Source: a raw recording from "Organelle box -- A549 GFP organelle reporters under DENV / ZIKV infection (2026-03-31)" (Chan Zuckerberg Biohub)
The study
Live human lung adenocarcinoma cells (A549), each well carrying one GFP-tagged organelle marker, were imaged in 3D every 6 h on a spinning-disk confocal, either uninfected (two wells) or after adding Dengue or Zika virus. The collection allows organelles and cell shape to be compared across conditions.

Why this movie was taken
It is one of 9 Zika fields (well D2) with the TOMM20 marker; there are also 9 Dengue fields (C2) and 17 uninfected fields (A2, B2). It was not selected for what it shows. Left panel: GFP-TOMM20, mitochondrial outer membrane, a maximum projection that may not span the whole cell depth, shown with gamma 0.7; the brightest parts can saturate. Right panel: label-free phase of the same field, one plane, reconstructed from brightfield. Four frames, at 0, 6, 12 and 18 h after the first; filming began a few hours after virus was added, dose not given. 0.352 µm per pixel. No channel reports which cells are infected. Cells can move, divide or detach unseen between frames. No correction for bleaching, drift or focus; fields of one well may overlap and are not independent replicates.

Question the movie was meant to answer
Do mitochondrial arrangement and brightness, and cell shape and number, change over 18 h in this virus-exposed well, and does any change differ from that in uninfected wells?

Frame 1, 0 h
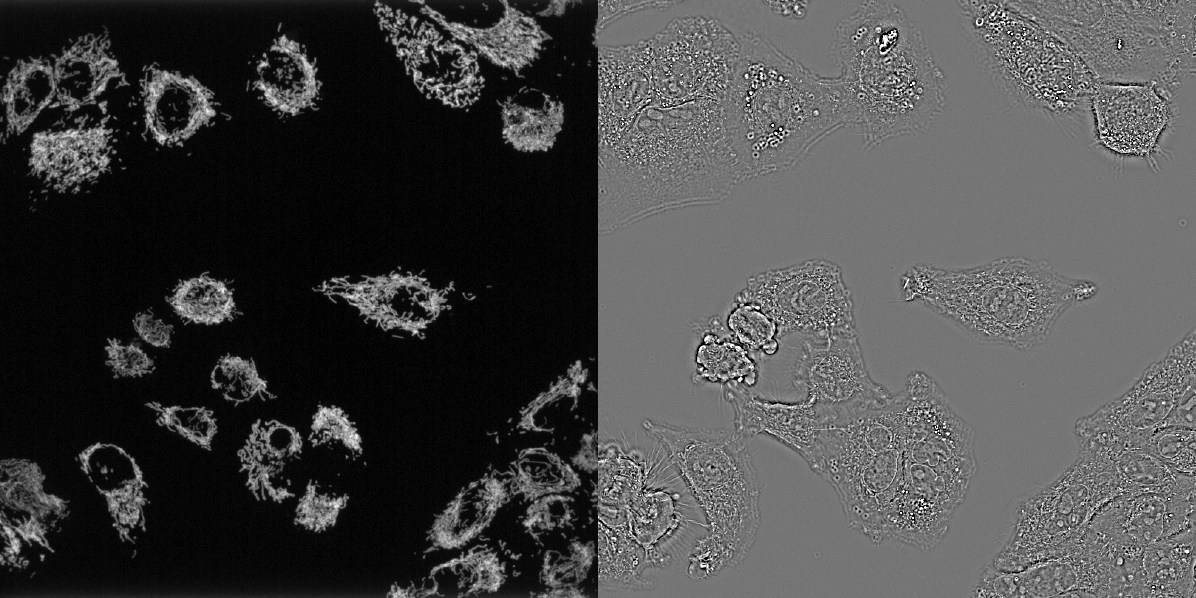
These A549 cells are lung adenocarcinoma epithelial cells that adhere in islands and still have open substrate to spread into. Their mitochondria normally form a dynamic network, shaped by fusion and fission and spread along microtubules. GFP-TOMM20 marks the outer membrane, where TOMM20 acts as a receptor for imported proteins, so it reports network shape and position but not membrane potential or respiration. Zika virus replicates on remodelled ER, which contacts mitochondria; in other work, flaviviruses have altered mitochondrial length, with the direction depending on virus and cell type. This series asks whether such changes, or cell loss, appear here.

A few hours after virus was added, most cells are spread and keep tubular mitochondria packed around dark, mitochondria-free nuclei. The isolated spindle-shaped cell extends tubules toward one pole, with only a few pieces toward the other, so its organelles are polarized. A neighbour in the upper group has shorter, more separate rods, showing that networks already vary between cells. Two small, rounded, blebby cells sit together beside the central island; they could be daughters respreading after division or cells in distress. Several upper cells contain refractile vesicles, possibly lipid droplets or vacuoles. None of this identifies infection, so this frame serves as an early post-exposure reference, not an uninfected baseline.

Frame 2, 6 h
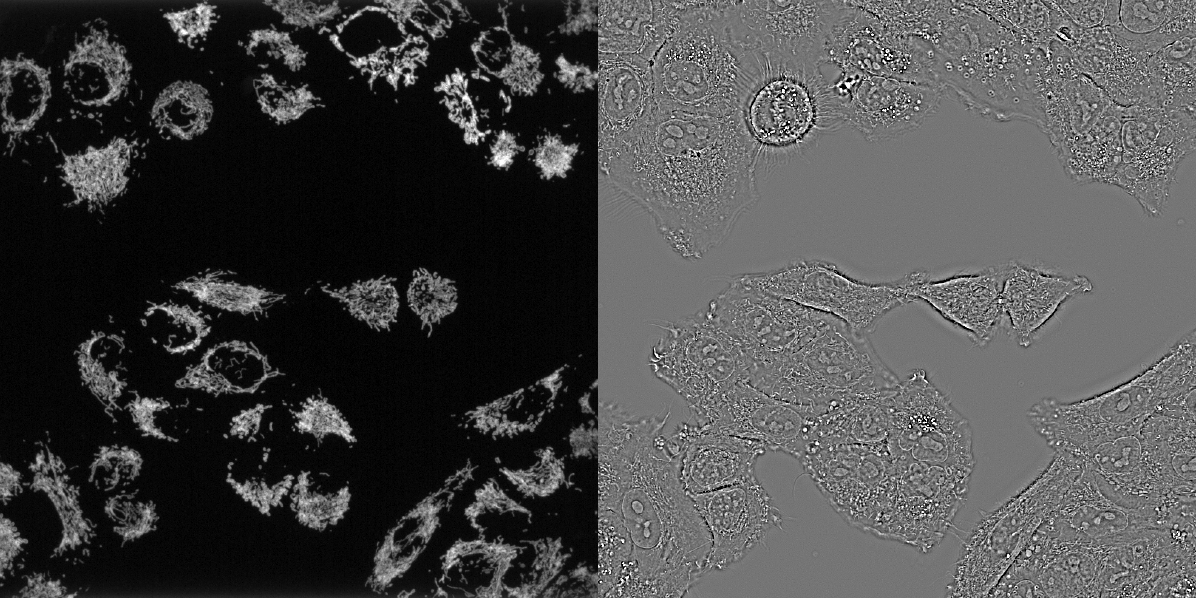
The cells keep dividing and spreading, with no sign of a wave of cell death. The isolated spindle cell has been replaced by two smaller cells that meet only at a narrow bridge with gaps on either side, most likely daughters late in separation. Each holds a compact mitochondrial network, as expected if division shared the organelles out. A second division probably happened below the central island, where one spread cell has given way to two small cells flanking a straight new border, each with its own curved network. In the upper group, a vacuolated cell has probably rounded for mitosis: a smooth sphere stands on radiating retraction fibres, which blebbing death would not readily produce. The small blebby pair has vanished and flat cells fill that side of the central island, closing its gap. This favours daughters respreading over distress, though identities are uncertain across 6 h.

Most mitochondria remain tubular and perinuclear. A few upper-right cells have shorter, thicker-looking, brighter pieces, and the large one beside the gap already carries round refractile vesicles through its thin cytoplasm. A cell with short rods was already present, so cell-to-cell variation or stress explains this as well as Zika does. Infection may simply be too early or too sparse to show.

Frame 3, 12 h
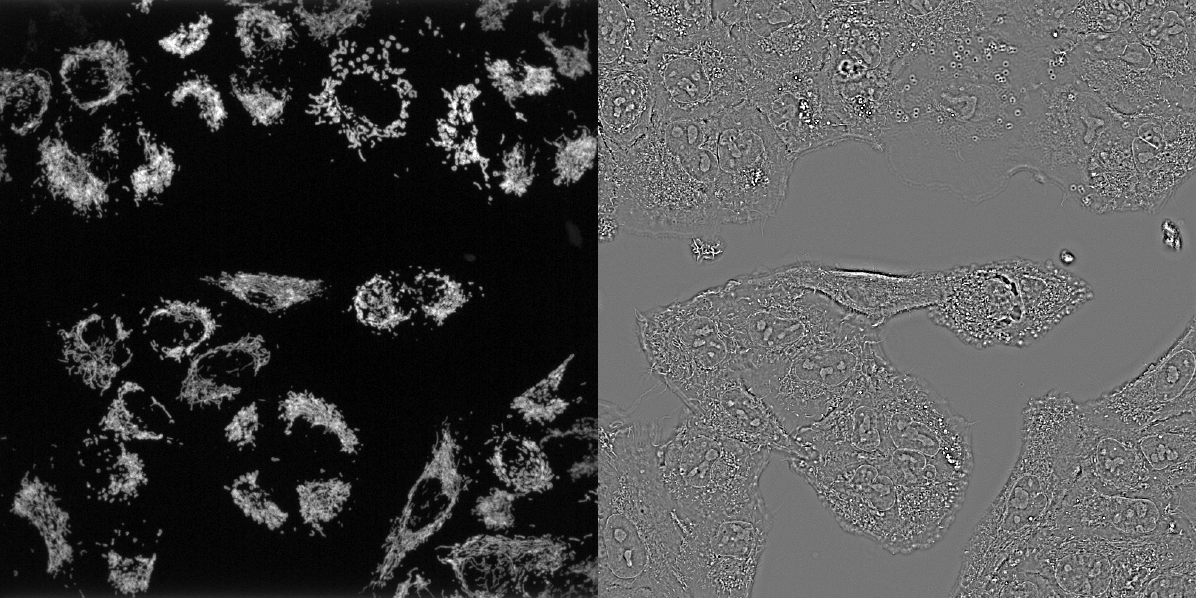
Mitochondrial form is diverging between cells. The large upper cell beside the gap has pushed its thin, ruffled lamella roughly 20–30 µm further into open substrate, and its thick tubules are breaking into separate beads and short rods around the nucleus: about 14 distinct pieces at 6 h have become about 23. Net fission would produce this; the pieces are not measurably wider than before, so swelling is not shown. Its round refractile vesicles are still scattered through the cytoplasm, many clear of any TOMM20 signal. The sister pair beside the central island, tubular at 6 h, now holds shorter pieces (about 6 rising to 24), and a dark, organelle-free crescent edges one nucleus. This fragmentation arose after their division, so it favours a later stress, perhaps infection, though uninfected cells can do the same.

The rounded sphere is gone and two crescent-shaped networks lie nearby, each beside a cluster of refractile vesicles like those of the rounded cell. They are probably its daughters, supporting mitosis. Meanwhile the central island's upper cells keep long tubules, so the response is not field-wide.

A few refractile, blebby bodies now lie in the gaps, two with faint TOMM20 signal. They are probably dying or detached cells, possibly drifted in, so some death has begun without visibly thinning the islands.

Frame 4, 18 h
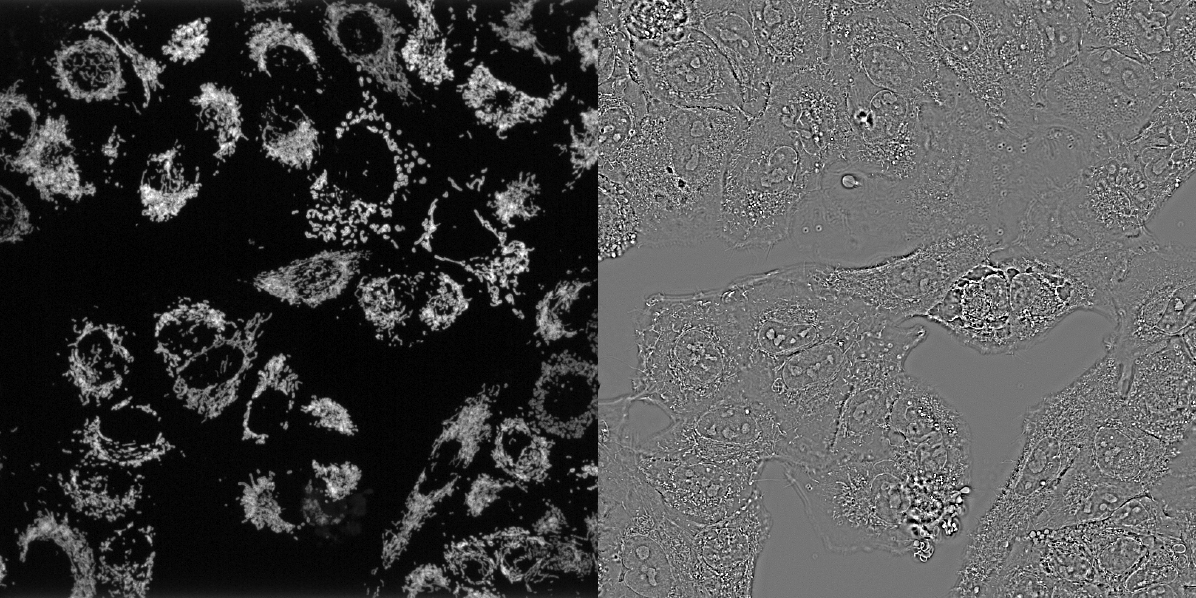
The cells are still spreading and migrating, and the islands are joining. The upper sheet has advanced across open substrate to meet the central island's spindle-shaped cell and sister pair, while the island itself stayed put, so this is cell movement rather than stage drift.

The large flattened cell leading this advance has fragmented further, from about 23 to over 50 beads and short rods around a wide, mitochondria-free nuclear region, without visible swelling. Fission outpacing fusion for hours has neither killed it nor stopped it spreading. Its neighbour instead draws some of its thick pieces into longer tubules around its nucleus, so remodelling is not one-way.

The sister pair keeps short pieces, and smooth, sharply rimmed compartments now surround its nuclei, with little or no TOMM20 signal inside. They are probably large vacuoles, although spaces opened by two rounding, contracting cells could look similar. Zika virus can cause massive cytoplasmic vacuolization in other cells (PMC7508361), and similar compartments occur at this time in two other Zika fields but were not seen in three uninfected fields. That makes this pair the strongest candidate for a viral effect, though nothing here reports infection.

A blebbing cluster with faint, diffuse TOMM20 signal sits on the central island's lower edge. It is probably a dying cell, but the four nuclei and networks there remain, so it may have drifted in. Death therefore stays local, and most other cells keep connected perinuclear networks.

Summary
A549 cells balance mitochondrial fusion and fission while they divide, adhere and migrate, and TOMM20 shows the network shape that results. At 0 h, most cells held perinuclear tubules, though shorter rods already occurred in one upper cell. By 6 h, the isolated spindle cell had probably divided into a sister pair, a cell below the central island had probably divided too, and an upper cell had rounded on retraction fibres, probably for mitosis. Two crescent-shaped networks near its site at 12 h were probably its daughters. Meanwhile, thick tubules in a large upper cell broke into beads and short rods, and the sister pair's networks shortened, suggesting net fission. The large cell fragmented further by 18 h (about 14, 23, then over 50 pieces) yet stayed spread as the upper sheet reached the central island. A neighbour gained longer tubules, so remodelling ran in different directions. By 18 h smooth, organelle-free compartments, probably vacuoles, surrounded the sister pair's nuclei. Blebby bodies appeared at 12 h and a probable dying cluster at 18 h, without visible island collapse. The stress behind these changes is unknown; infection is one possibility.

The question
Yes for change within this field; only tentatively for a difference from uninfected wells. Mitochondrial pieces per unit of mitochondrial area rose 49% over 18 h here and 44% and 29% in two other fields of this well, against 9%, 25% and −2% in three uninfected fields. Pieces of small size held 7–9% of mitochondrial area at 18 h in the Zika fields and about 7% in the uninfected ones. The excess is modest, and beaded cells also occur without virus. TOMM20 brightness does not separate the groups (+7%, +2%, +2% against +2%, 0, −3%). Mitochondria-covered area, a rough guide to growth and immigration, rose 55% here, 30–33% in the other Zika fields and 37–57% in uninfected fields, so no cell loss shows in this field. The clearest shape difference is the rimmed compartments, seen at 18 h in all three Zika fields examined and in none of the three uninfected. These fields come from one virus-exposed well and two uninfected wells, without an infection marker, so a well effect cannot be excluded and no single cell can be called infected.

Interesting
1. The large upper cell kept fragmenting from 6 to 18 h while it remained spread at the advancing front, and its pieces did not measurably widen. Zika virus has produced short rods and swollen puncta in neural cells at 24 h (PMC7785723), but altered fission may instead accompany migration or another stress. The shape change is clear; its cause is not. Membrane-potential imaging and later viral-antigen staining would separate these.

2. The probable sisters both went from tubular at 6 h to shorter pieces at 12–18 h, and both were bordered by smooth compartments at 18 h. They may have inherited a common state, perhaps infection before division, or shared local stress. The compartments could be vacuoles of swollen ER, as proposed for paraptosis-like death in Zika-infected muscle cells (PMC7508361), or spaces beside contracting cells. I am moderately confident in the parallel change, less so in the lineage and in vacuole identity. An ER marker, 3D imaging and an infection reporter would test this.

3. Round refractile vesicles were already scattered through the large cell at 6 h, remained at 12 h and looked sparser at 18 h. Many lay clear of TOMM20 signal, so they are not simply its beaded mitochondria; lipid droplets or other vacuoles are likelier. Zika infection has reduced lipid droplets in other cells (PMC7381349), but the loss here could be focus, since the phase image is one plane. Registered 3D imaging with lipid and endolysosomal dyes would identify them.

